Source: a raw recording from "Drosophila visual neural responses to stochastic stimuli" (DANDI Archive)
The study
The authors alter ion channel expression in single cell types of the motion-detection circuit in the fly optic lobe, and ask how the timing of excitatory and inhibitory inputs sets the speed tuning of motion detection. Mi1 is one of the excitatory medulla inputs to the direction-selective T4 cells, which respond to moving light edges.

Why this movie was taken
It is one of many recordings of Mi1 neurons in manipulated and control flies, collected to measure their responses to visual stimuli; it was not picked for any event. This living female carries RNAi against the calcium channel cacophony in Mi1. Mi1 expresses GCaMP6f (brighter when calcium rises), imaged by two-photon at 930 nm. There is one fluorescence panel. The clip runs 0 to 59.69 s (195 frames, each averaging 4 raw frames, about 0.31 s apart), taking the stated 13 Hz rate; the file's header conflicts (3 Hz). It is an excerpt (raw frames 3621-4400 of 11576). What stimulus was shown and when is not stored. Scale is not recorded and orientation may be changed. Frames appear already motion-corrected, so jumps or black margins can occur; smoothing is 1 px and contrast is fixed. Stripes or uniform flicker are probably stray stimulus light.

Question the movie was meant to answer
Does calcium in Mi1 neurons with this RNAi change over time during a visual-stimulus session, and if so where and how fast?

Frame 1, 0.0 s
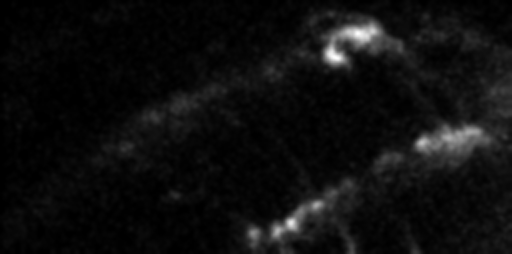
Mi1 neurons are columnar interneurons of the fly medulla, repeated roughly once per point in visual space. From other work, each receives input from the lamina neuron L1 but responds with the opposite sign, so calcium in Mi1 rises when light increases (PMC6845231), and arborises mainly in layers M1, M5 and M9/10. In M10 it contacts T4 dendrites and is probably cholinergic, giving them a key excitatory input (PMC5435463). Depolarisation opens voltage-gated calcium channels, including cacophony, the Cav2-type channel that drives transmitter release (PMC11828482). Here RNAi targets cacophony in Mi1, so GCaMP6f asks how much calcium still enters, and how fast, through any remaining cacophony and other routes.

The frame shows two roughly parallel bands of Mi1 arbors separated by a dark layer, crossed by faint threads that are probably the neurites linking one cell's arbors. More neurites leave the far side of the lower band. Very faint rounded bodies lie outside the upper band, where Mi1 somata would be expected. If they are somata, the upper band is M1 and the lower band is probably M5, and the M9/10 terminals that feed T4 lie beyond the field.

Calcium signal is uneven: one curled arbor cluster in the upper band and two stretches of the lower band are bright, while neighbouring arbors are dim. These columns could be more active, or simply hold more sensor or lie better in focus. One frame cannot separate these, so this is only the starting state.

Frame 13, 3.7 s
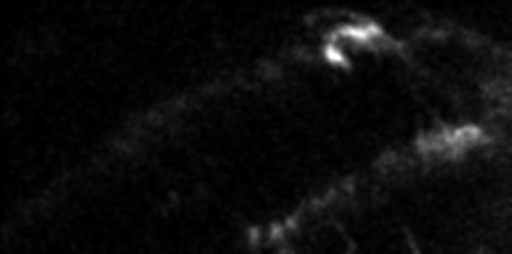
Calcium probably falls in one group of lower-band Mi1 arbors, while the curled upper cluster stays high. The beaded stretch at the near end of the lower band holds its signal to 0.9 s, drops by 1.2 s, partly recovers at 1.8 s, then stays dim from 2.5 s, at less than half its starting signal. The other bright lower stretch fades more slowly and less, mostly at its inner end. Because the upper cluster changes by only a few percent, a change in laser power or stray light cannot explain this.

A likely cause is that these columns lost depolarising drive, so voltage-gated channels closed and pumps cleared the calcium. GCaMP6f loses half its signal in about 0.3 s at 20 °C in vitro (PMC5138832), so the stepped decline over about 2 s is slower than the sensor alone. The neurite leaving the near stretch, the faint thread above it and a patch of the upper band fade in step with it, as falling calcium throughout one Mi1 cell would make them do. If so, the knockdown has not abolished calcium dynamics here. Because the far stretch dims as well, a small focus shift remains possible.

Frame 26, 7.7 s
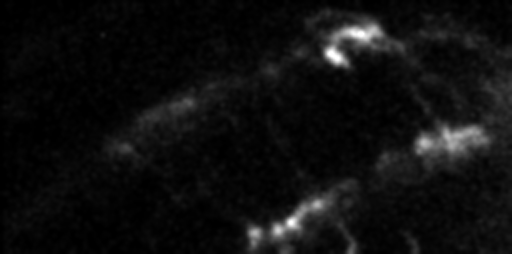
Calcium probably rises again in the near stretch of lower-band Mi1 arbors, so the earlier dimming was reversible and was not bleaching. The beads stay dim with a weak partial recovery around 5.2 to 5.5 s, fall back by 6.5 s, then climb at 7.1 s and are clearly brightest at 7.7 s, about three times their 4.3 s low. A patch of the outer upper band, the thread between the layers and the neurite leaving the lower band all rise with them.

A rise shared by arbors in both layers and the neurites joining them is what renewed depolarisation of whole Mi1 cells would produce, since voltage spreads along each neurite and opens calcium channels in its separate arbors. The beads at the outer end jump only in the last frame, together with a different upper patch, so they probably belong to a second cell. The roughly 1 s rise would reflect the drive more than GCaMP6f. Remaining cacophony or other channels could carry this calcium. The curled cluster barely changes, and only its brightest core is clipped by the display, so a global brightness change is unlikely. A focus shift that favours these cells is not excluded.

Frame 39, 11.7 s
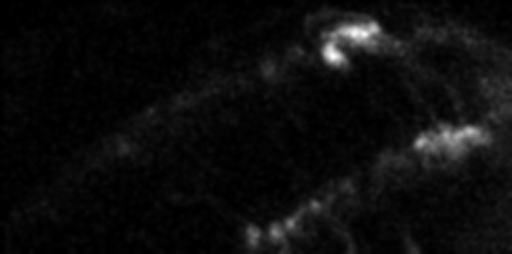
Calcium in the Mi1 cell of the near lower stretch probably goes up and down repeatedly. The middle of this chain loses about half its signal in one frame by 8.0 s, climbs to its highest so far at 9.2 s, stays high to 10.2 s, weakens at 10.5 s, partly returns at 11.1 s and is dim at 11.7 s. A patch of the outer upper band and the thread between the layers follow each of these turns, and the departing neurite follows the main rise and fall.

Arbors in two layers and the neurites linking them would share such swings if calcium entered and was cleared throughout one cell. A loss of about half per frame is as fast as GCaMP6f is expected to report, with a half-decay near 0.3 s at 20 °C (PMC5138832), so true clearance could be faster. The end beads follow a different course: they dim at 8.9 s while the middle recovers, and hold up better at 11.4 to 11.7 s. They share their timing with their own upper patch, so two neighbouring columns seem to have separate activity. Small movement through the focal plane may add to this, but would not readily sort the signal by cell.

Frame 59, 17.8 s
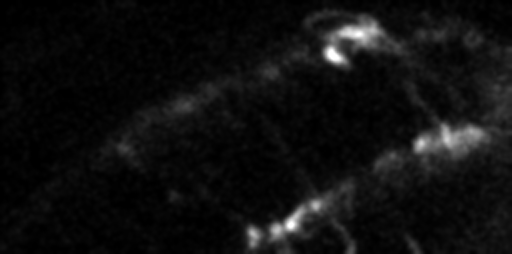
The Mi1 cell of the near lower stretch goes through two brightenings, which calcium entry explains well. The middle beads and the process joining them brighten by 12.6 s, weaken unevenly from 13.5 s to a low from 15.7 to 16.6 s, then recover through 17.2 s and strongly by 17.8 s. The matching patch of the outer upper band, the thread between the layers and the departing neurite rise and fall with them, while the curled cluster changes by only a few percent.

This fits depolarisation of one cell, with calcium entering through residual cacophony or other channels in all its arbors. The slow fade, about 2 to 3 s, would then reflect waning drive, since GCaMP6f is faster. The neighbouring end beads peak later, at 13.5 s, and are at their brightest so far just as the middle beads weaken. Their own patch of upper band peaks with them, so a second column was probably depolarised about a second after the first. By 17.8 s the two cells rise together. A shift in focus could exaggerate these changes, but it would have to dim one cell in both layers while brightening its neighbour in both.

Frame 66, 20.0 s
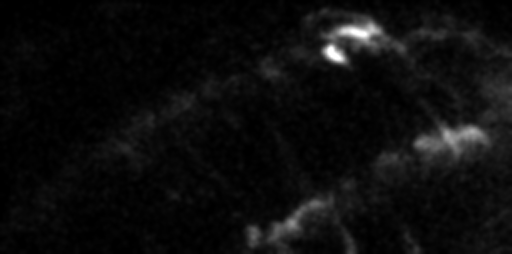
Calcium in the near lower Mi1 cell falls back unevenly from its 17.8 s peak. The middle beads lose about a quarter of their signal by 18.5 s, hover, recover at 19.7 s and drop again by more than a third one frame later, at 20.0 s. The outer upper band does not simply fade: its patch recovers at 19.4 to 19.7 s and falls at 20.0 s together with the middle beads.

A fall in both layers fits a cell that lost depolarising drive and cleared its calcium, and GCaMP6f decay is fast enough for the last drop. The end beads decline steadily instead, reaching their low at 19.4 to 19.7 s while the middle beads recover, so they probably report a second cell whose drive ended earlier. The far lower stretch also dims at 20.0 s, and a distinct neurite now stands out across it. The focal slice may have changed slightly there, but the curled cluster is equally bright. The knockdown has therefore probably not stopped calcium changes in these columns, although their kinetics remain approximate.

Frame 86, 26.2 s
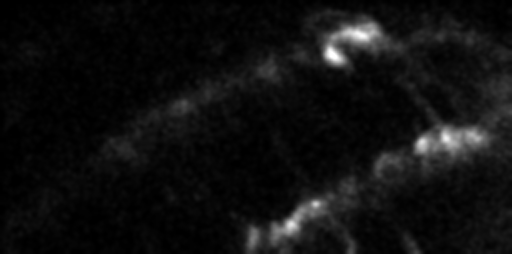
The Mi1 arbors of the lower band brighten in sequence by 26.2 s, probably because separate columns are depolarised at slightly different moments. The near lower stretch first stays high, with peaks at 20.3 and 21.8 s, then collapses over two frames after 22.2 s. It stays dim until 25.5 s and triples by 26.2 s. The far lower stretch leads it: its inner bead nearly doubles in one frame at 25.8 s, to its brightest so far, and is already falling as the near stretch peaks.

The near cell's upper patch, thread and departing neurite rise with its arch, so the whole cell takes part. The end beads share the 21.8 s peak more strongly than the 26.2 s one, again as separate cells would. The curled cluster stays within a few percent, so light or laser changes are unlikely.

Focus may still contribute: at 26.2 s a dim arbor between the lower stretches resolves into a ring. However, a rise that passes from one stretch to the next within 0.3 s, with each neurite following its own arbors, modestly favours calcium entry that survives the knockdown.

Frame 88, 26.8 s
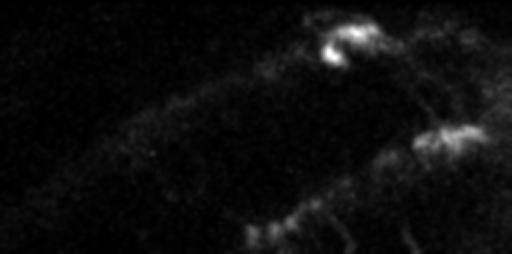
The Mi1 arbors in both layers lose most of the brightness they had gained at 26.2 s, as they would if depolarisation ended and calcium was pumped out. The near lower stretch loses nearly half its signal by 26.5 s and more by 26.8 s, its middle beads losing much more than its end bead. The outer upper band, the thread and the departing neurite fade over the same two steps, while the far lower stretch mostly holds at 26.5 s and drops at 26.8 s.

At 26.5 s the near stretch keeps its arched outline although the beads are much dimmer, and the departing neurite dims in proportion rather than blurring away. A fall within about 0.3 to 0.6 s is close to the limit of GCaMP6f decay, whose half-time is about 0.3 s at 20 °C (PMC5138832), so true clearance could be faster. The curled cluster keeps its brightness and form, and only its core is clipped, so illumination did not drop. The neighbouring ring blurs into a patch by 26.8 s, so focus may have shifted a little, but a brief calcium rise despite the knockdown is the better explanation.

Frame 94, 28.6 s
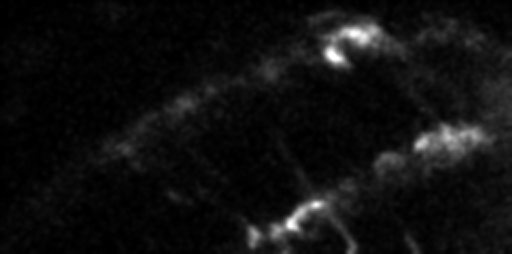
The Mi1 cell of the near lower stretch returns to high calcium signal by 28.6 s, probably through renewed depolarisation. Its middle beads stay low through 27.1 to 27.4 s, rise at 27.7 s, slip back at 28.0 s, then brighten strongly into a smooth arch at 28.3 and 28.6 s, about threefold above the low and the highest level so far. The end beads and the outer upper band also strengthen, mainly in the last frame, while the curled cluster and far lower stretch change little.

The neurite leaving the arch and the thread toward the upper layer brighten at the same steps, and so does a patch in the upper layer. Together they trace what is probably one Mi1 cell, and calcium entering the whole cell would brighten all of its parts in this way. The sharpening of these neurites is therefore no argument for refocusing. The neighbouring arbor again resolves into a curved outline, so some change of slice may add to the rise. The two-step climb over about 1 s is slow for GCaMP6f and would reflect the drive, with calcium carried by residual cacophony or other channels.

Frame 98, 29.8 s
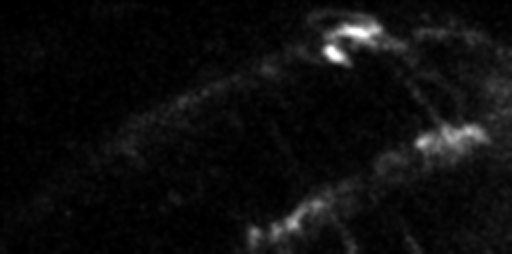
The Mi1 cell of the near lower stretch loses its high signal over two frames, as calcium clearance after the end of depolarisation would produce. Its middle arch drops by about a third by 28.9 s, reaches its lowest near 29.2 s at less than half the peak, and recovers only partly by 29.8 s. The thread toward the upper layer, the departing neurite and the matching upper patch dim in step, so the whole cell seems to lose calcium. Falls of this size per frame are within the limit of GCaMP6f decay.

The end beads fall less, and the far lower stretch peaks at 29.5 s, when the near arch is still dim, so neighbouring columns are not driven together. The curled cluster keeps its brightness within a few percent. Its form barely changes at the first drop, which argues against a sudden shift of the focal plane there. By 29.8 s its lower lobe looks more separate and a loop above it sharpens, so slight movement may follow. Residual calcium entry under the knockdown is therefore the likelier reading, although this drop gives only an upper limit on the clearance time.

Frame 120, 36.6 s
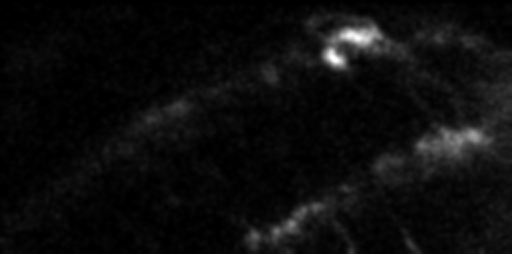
The Mi1 cell of the near lower stretch fires off one strong, brief calcium signal and then subsides. It peaks at 30.2 s, at a level close to its earlier highs, falls by about half within a frame, fluctuates, peaks again at 31.7 to 32.0 s and is low from 32.6 s, with weak recoveries near 34.8 and 35.7 s. Its upper patch, thread and departing neurite follow these turns, as calcium moving with the voltage of one cell would.

The far lower stretch also peaks at 32.0 s at its inner bead and declines unevenly to less than half by 36.6 s, when its arbors are a diffuse patch and the neurite above them is faint. Waning depolarisation could dim bead and neurite together, but would not by itself blur the arbors, and the curled cluster's lower lobe also dips by about a tenth at 36.6 s. Leaving the focal plane probably contributes there.

At 36.6 s the near cell's upper patch brightens a frame before its lower arch rises clearly. Calcium might start in the upper arbor, but one frame is too little to tell, and the knockdown's effect remains unmeasured.

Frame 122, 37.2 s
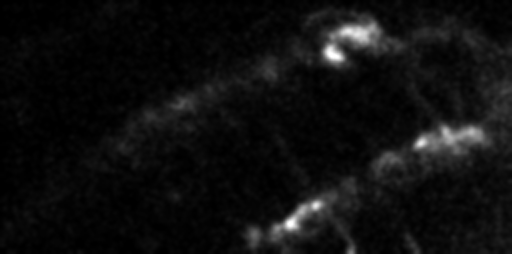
The lower-band Mi1 arbors return to strong signal within about 0.6 s, most simply because calcium rises again in at least two columns. The near stretch becomes a bright continuous arch by 36.9 s, and its beads brighten further by 37.2 s, more than doubling overall. Its departing neurite, the thread above it and its patch of upper band rise at both steps, so one whole cell appears to depolarise.

The far stretch regains its compact inner-end bead, also about doubling, and the neurite toward the upper layer. Part of that gain may be a return to focus, because its arbors were diffuse at 36.6 s and the curled cluster's lower lobe also recovers slightly. The arbor between the stretches again resolves into a ring. The end beads rise only a little by 37.2 s, so not every neighbouring cell takes part. GCaMP6f is fast enough to report this rise, and calcium could enter through residual cacophony or other channels. Lacking a calcium-insensitive marker, the movie cannot divide the far stretch's gain between calcium and focus.

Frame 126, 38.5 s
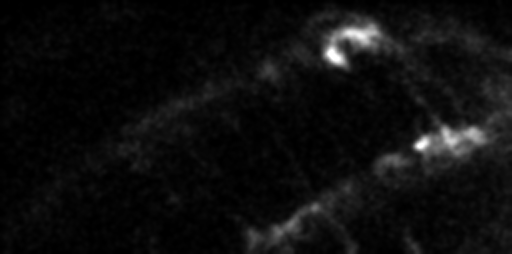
The Mi1 arbors of the near lower stretch lose signal in two phases, which falling calcium explains better than a change of focus. Their two bright beads dim modestly by 37.5 s and weaken little by little to 38.2 s, while the arch, its departing neurite and the thread above it remain visible. Waning depolarisation with calcium being pumped out could produce this slow phase, since GCaMP6f decays faster.

By 38.5 s the same arbors fall sharply, by nearly half, to a thin, dim arch, and the upper patch, thread and departing neurite dim with them. The arch is still traceable, as it was at 26.5 s, so its loss of brightness is not simply blur. Meanwhile the neighbouring end beads peak at 37.8 s, together with their own upper patch, and then fade, so a second column lags the first by about half a second. The far lower stretch keeps its signal and its inner-end bead brightens, which rules out a uniform drop in illumination.

The curled cluster's lower lobe joins its arch more fully at 38.5 s, so slight movement is possible, but calcium seems to change column by column despite the knockdown.

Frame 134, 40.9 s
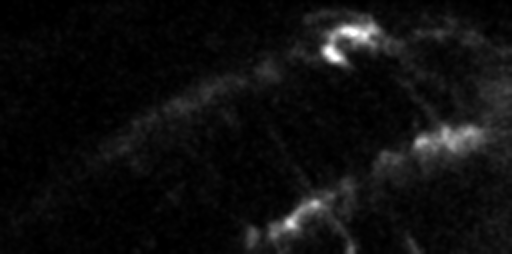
The Mi1 cell of the near lower stretch regains signal while the far lower arbors lose theirs, as two columns with separate drive would. The near stretch dims further at 38.8 s, when its arch and departing neurite almost vanish, then more than doubles by 39.4 s in two steps. The thread above it and its patch of upper band follow the same course, so the fall and recovery involve the whole cell and fit clearance of calcium followed by renewed entry.

The near arch then stays fairly bright, fluctuating, through 40.9 s. The far stretch's inner-end bead is brightest from 38.5 to 39.1 s, when the near arch is darkest, and declines unevenly by about a quarter. The neurite above it stays well visible, peaking at 39.7 s, so those arbors have not simply left the focal plane.

A tilting slice could also brighten one region as another dims. However, the end beads beside the near arch stay low throughout, and the curled cluster changes only slightly, which a tilt would not easily produce. Calcium entry that survives the knockdown is the simpler reading, though a focus change is not excluded.

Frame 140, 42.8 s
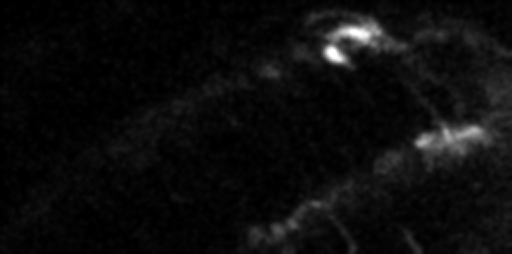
The near lower Mi1 arbors and the outer upper band lose signal together by 42.8 s, most simply because calcium is cleared after a last brief rise. The near arch dips at 41.2 s, recovers at 41.5 s, dips at 41.8 s, and brightens at 42.2 s with its thread toward the upper layer. It then drops by nearly half at 42.5 s and further by 42.8 s. Lost depolarisation would produce this, and a fall of about half per frame is as fast as GCaMP6f normally reports. The last arch is thin but crisp, its departing neurite is dimmer but in place, and its patch of upper band falls by the same proportion.

The end beads peak with it at 42.2 s, together with their own upper patch. The far stretch differs: its inner bead is bright at 41.2 to 41.5 s and has fallen by 41.8 s, and the neurite above it fades gradually to 42.8 s. By then a neurite is seen crossing those arbors as at 20.0 s, but their overall pattern is no closer than that of many other frames, so this is not good evidence of a shared depth. The curled cluster keeps its form and brightness, which favours calcium over focus.

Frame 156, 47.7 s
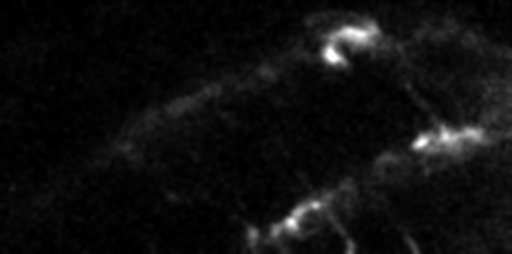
The Mi1 arbors of the near lower stretch and the matching patch of the outer upper band rise and fall together, as calcium entering one cell would make them do. Both are weak to 44.6 s, rise briefly at 44.9 s, brighten again at 46.2 s, fall by 46.8 s, then climb over three steps to their strongest at 47.7 s. The thread between the layers and the departing neurite follow. Brief depolarisations of this cell would produce this, with calcium cleared between them at a pace GCaMP6f can report.

The end beads join only the last rise, peaking at 47.4 to 47.7 s with their own upper patch. The far lower stretch is weak at 46.2 s, when the near cell is up, brighter at 46.5 to 46.8 s as it falls, and joins the rise at 47.4 to 47.7 s. Three columns therefore seem to differ during the smaller events and to share the largest, as they might if a common stimulus drove them unequally.

The curled cluster varies by a few percent and its lobe joins its arch at 47.7 s, so slight movement is possible. Calcium entry despite the knockdown is favoured, but the stimulus is unknown.

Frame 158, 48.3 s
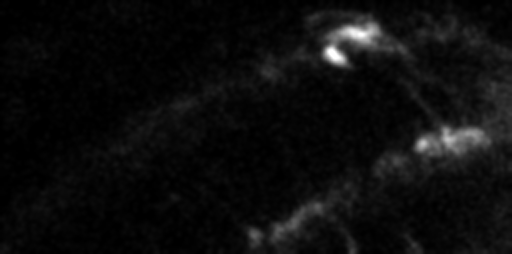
The Mi1 arbors of the near lower stretch and the outer upper band lose their 47.7 s signal within about 0.6 s, as calcium clearance after a brief depolarisation would produce. The near beads dim by about a fifth by 48.0 s, when the thread above them is still present, and by 48.3 s only a weak arbor remains at about half the peak. The upper patch holds at 48.0 s and falls at 48.3 s, and the departing neurite dims over the same steps. A fall of this speed is close to what GCaMP6f can follow, so true clearance could be faster.

The far stretch's inner-end bead loses about a third as well, so more than one column seems to lose its drive together. By 48.3 s the far arbors show two lobes crossed by a neurite, but their overall pattern does not match that at 20.0 or 42.8 s, so they give no sign of a return to one particular depth. The curled cluster keeps its form and is slightly brighter, which rules out a drop in illumination and gives little support to a sudden focus change. Residual calcium entry under the knockdown is the better reading.

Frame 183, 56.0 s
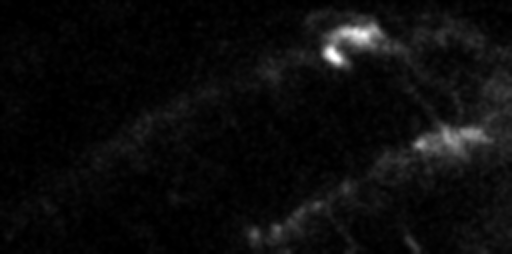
The Mi1 cell of the near lower stretch goes through a phase of moderate calcium signal and then a quiet one. Its middle arch is fairly low to 49.8 s, rises within a frame at 50.2 s and stays moderately bright, dipping and recovering, until 52.3 s. It falls by 52.9 s to less than half and is a thin chain of dim beads to 56.0 s. The matching patch of the upper band, the thread and the departing neurite follow this course, so the whole cell is probably depolarised for about 2 s and then repolarises and clears its calcium.

The end beads stay low throughout, which again marks them as a separate cell. The far stretch's inner-end bead peaks at 51.1 s, during the near cell's plateau, and its arbors and the neurite above them fade by 53.5 s. That shared loss could be waning drive in several columns or a small focus shift. The curled cluster is as bright as before when the others are dim, so illumination has not changed.

The low state of more than 3 s shows little calcium entry here, but with the stimulus unknown it may reflect missing drive as easily as the knockdown.

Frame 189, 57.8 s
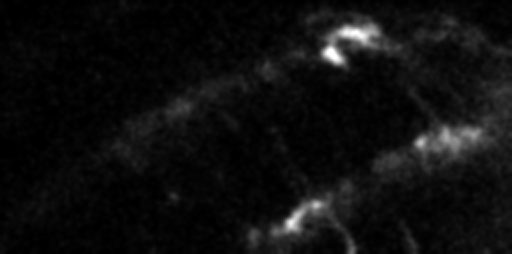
The Mi1 cell of the near lower stretch regains signal in two steps, and calcium entry can explain both. Its middle arch brightens from 56.3 s to about twice as bright at 56.9 s, dips slightly through 57.5 s, and is strongest at 57.8 s, about three times its 56.0 s level. The matching patch of the outer upper band rises and dips with it almost exactly. The departing neurite nearly doubles by 56.9 s and the thread toward the upper layer also brightens, and both are strongest at 57.8 s.

Depolarisation of one cell would raise calcium in both layers and in the neurites between them, as seen. The end beads rise modestly to 57.2 s with their own upper patch and then decline, so a neighbouring column is driven weakly and on its own schedule. The far stretch dips at 57.2 s and recovers by 57.8 s, without following the near cell, which argues against a change in illumination or a movement of the whole tissue. Residual calcium entry despite the knockdown is therefore likely, although a local shift in depth cannot be excluded without a reference signal.

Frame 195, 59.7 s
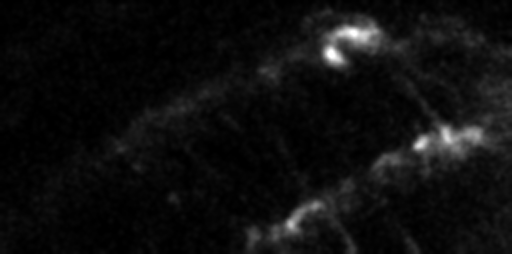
The Mi1 cell of the near lower stretch loses signal modestly over about a second, as waning depolarisation would make it do. The near arch is bright until 58.2 s, slightly dimmer at 58.5 to 58.8 s and lower, fluctuating, from 59.1 s onward. Its patch of upper band fades with it, more slowly than GCaMP6f decays, so the drive itself probably wanes.

At 58.8 s the thread toward the upper layer lines up with the departing neurite across the arch, probably one Mi1 cell running through both layers. Both dim from 59.1 s together with the arch. The far lower stretch does the opposite: its inner bead brightens by about a quarter to 59.7 s, its arbors separate into crisp beads, and the neurite rising from it stays bright. Another column may be depolarising as this one repolarises. The arbor between the stretches also resolves into a curved outline, so a small shift in depth may contribute on that side, while the curled cluster changes little.

Across the clip, signal varies within a second, cell by cell and in both layers of a cell together. Residual calcium entry under the knockdown is therefore the better explanation, though not proven.

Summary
Mi1 neurons repeat column by column and, from other work, depolarise to light increases and excite T4. Depolarisation opens calcium channels, including cacophony, which is knocked down here; GCaMP6f reports the calcium that still enters.

Two arbor layers are joined by thin neurites. Faint bodies outside the upper band, probably somata, suggest the layers are M1 and M5, leaving the terminals on T4 outside the field. The near lower stretch changed most, roughly threefold, with high points near 9.2, 12.6, 17.8, 20.3, 26.2, 28.6, 30.2, 37.2, 42.2, 47.7 and 58.2 s, and low phases near 4, 16, 23, 38.8, 42.8 to 45.5 and 53 to 56 s. Its arch, departing neurite, thread and one upper patch brightened and dimmed together (r about 0.9), tracing one Mi1 cell. The adjacent end beads followed their own course with a different upper patch (r 0.77), and the far stretch a third. The curled cluster stayed within a few percent; only its core was clipped.

Brief depolarisations of single cells explain this best. The near cell's arch and neurites kept their width and position from dim to bright, and nothing else came into focus as it dimmed. Small movements did occur, and may add to changes in the far stretch.

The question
Probably yes. Calcium-dependent signal changes cell by cell, most strongly in the cell through the near lower arch and its upper patch. It rises over about 0.3 to 1 s and falls over about 0.3 to 3 s. The fastest drops, about half per frame, match the GCaMP6f limit (half-decay 0.29 s at 20 °C in vitro, PMC5138832), so clearance may be faster. If the header's 3 Hz is the true raw rate, these times are about four times longer.

Without a calcium-insensitive marker, depth change is made unlikely but not excluded. One control fly from the same study showed strong cycles across many arbors in both layers, but two others changed little or only in isolated events, and without stimulus times none of this measures visual responses or the knockdown's effect. Which channels carry the calcium is also unknown.

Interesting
1. Neighbouring cells had separate time courses: the end beads peaked at 13.5 s as the middle arch weakened, and the far bead at 25.8 s, one frame before the arch. They may view different points of a changing scene, or differ in knockdown. I am confident of the separation, not of its cause. Local light flashes would test it.

2. The near cell waxed and waned about every 10 s. This could follow a repeating stimulus or slow body rhythm. Confidence is low, because the rhythm is not clearly above chance here, though a control fly cycled strongly at a similar period. Aligning to stimulus times would settle it.

3. The curled cluster stayed bright and almost constant from 0.0 to 59.7 s while the near cell changed threefold. These arbors may lack drive, hold more sensor, or have high resting calcium. The constancy is certain, the cause unknown. A calcium-insensitive red marker and cacophony staining would separate these.

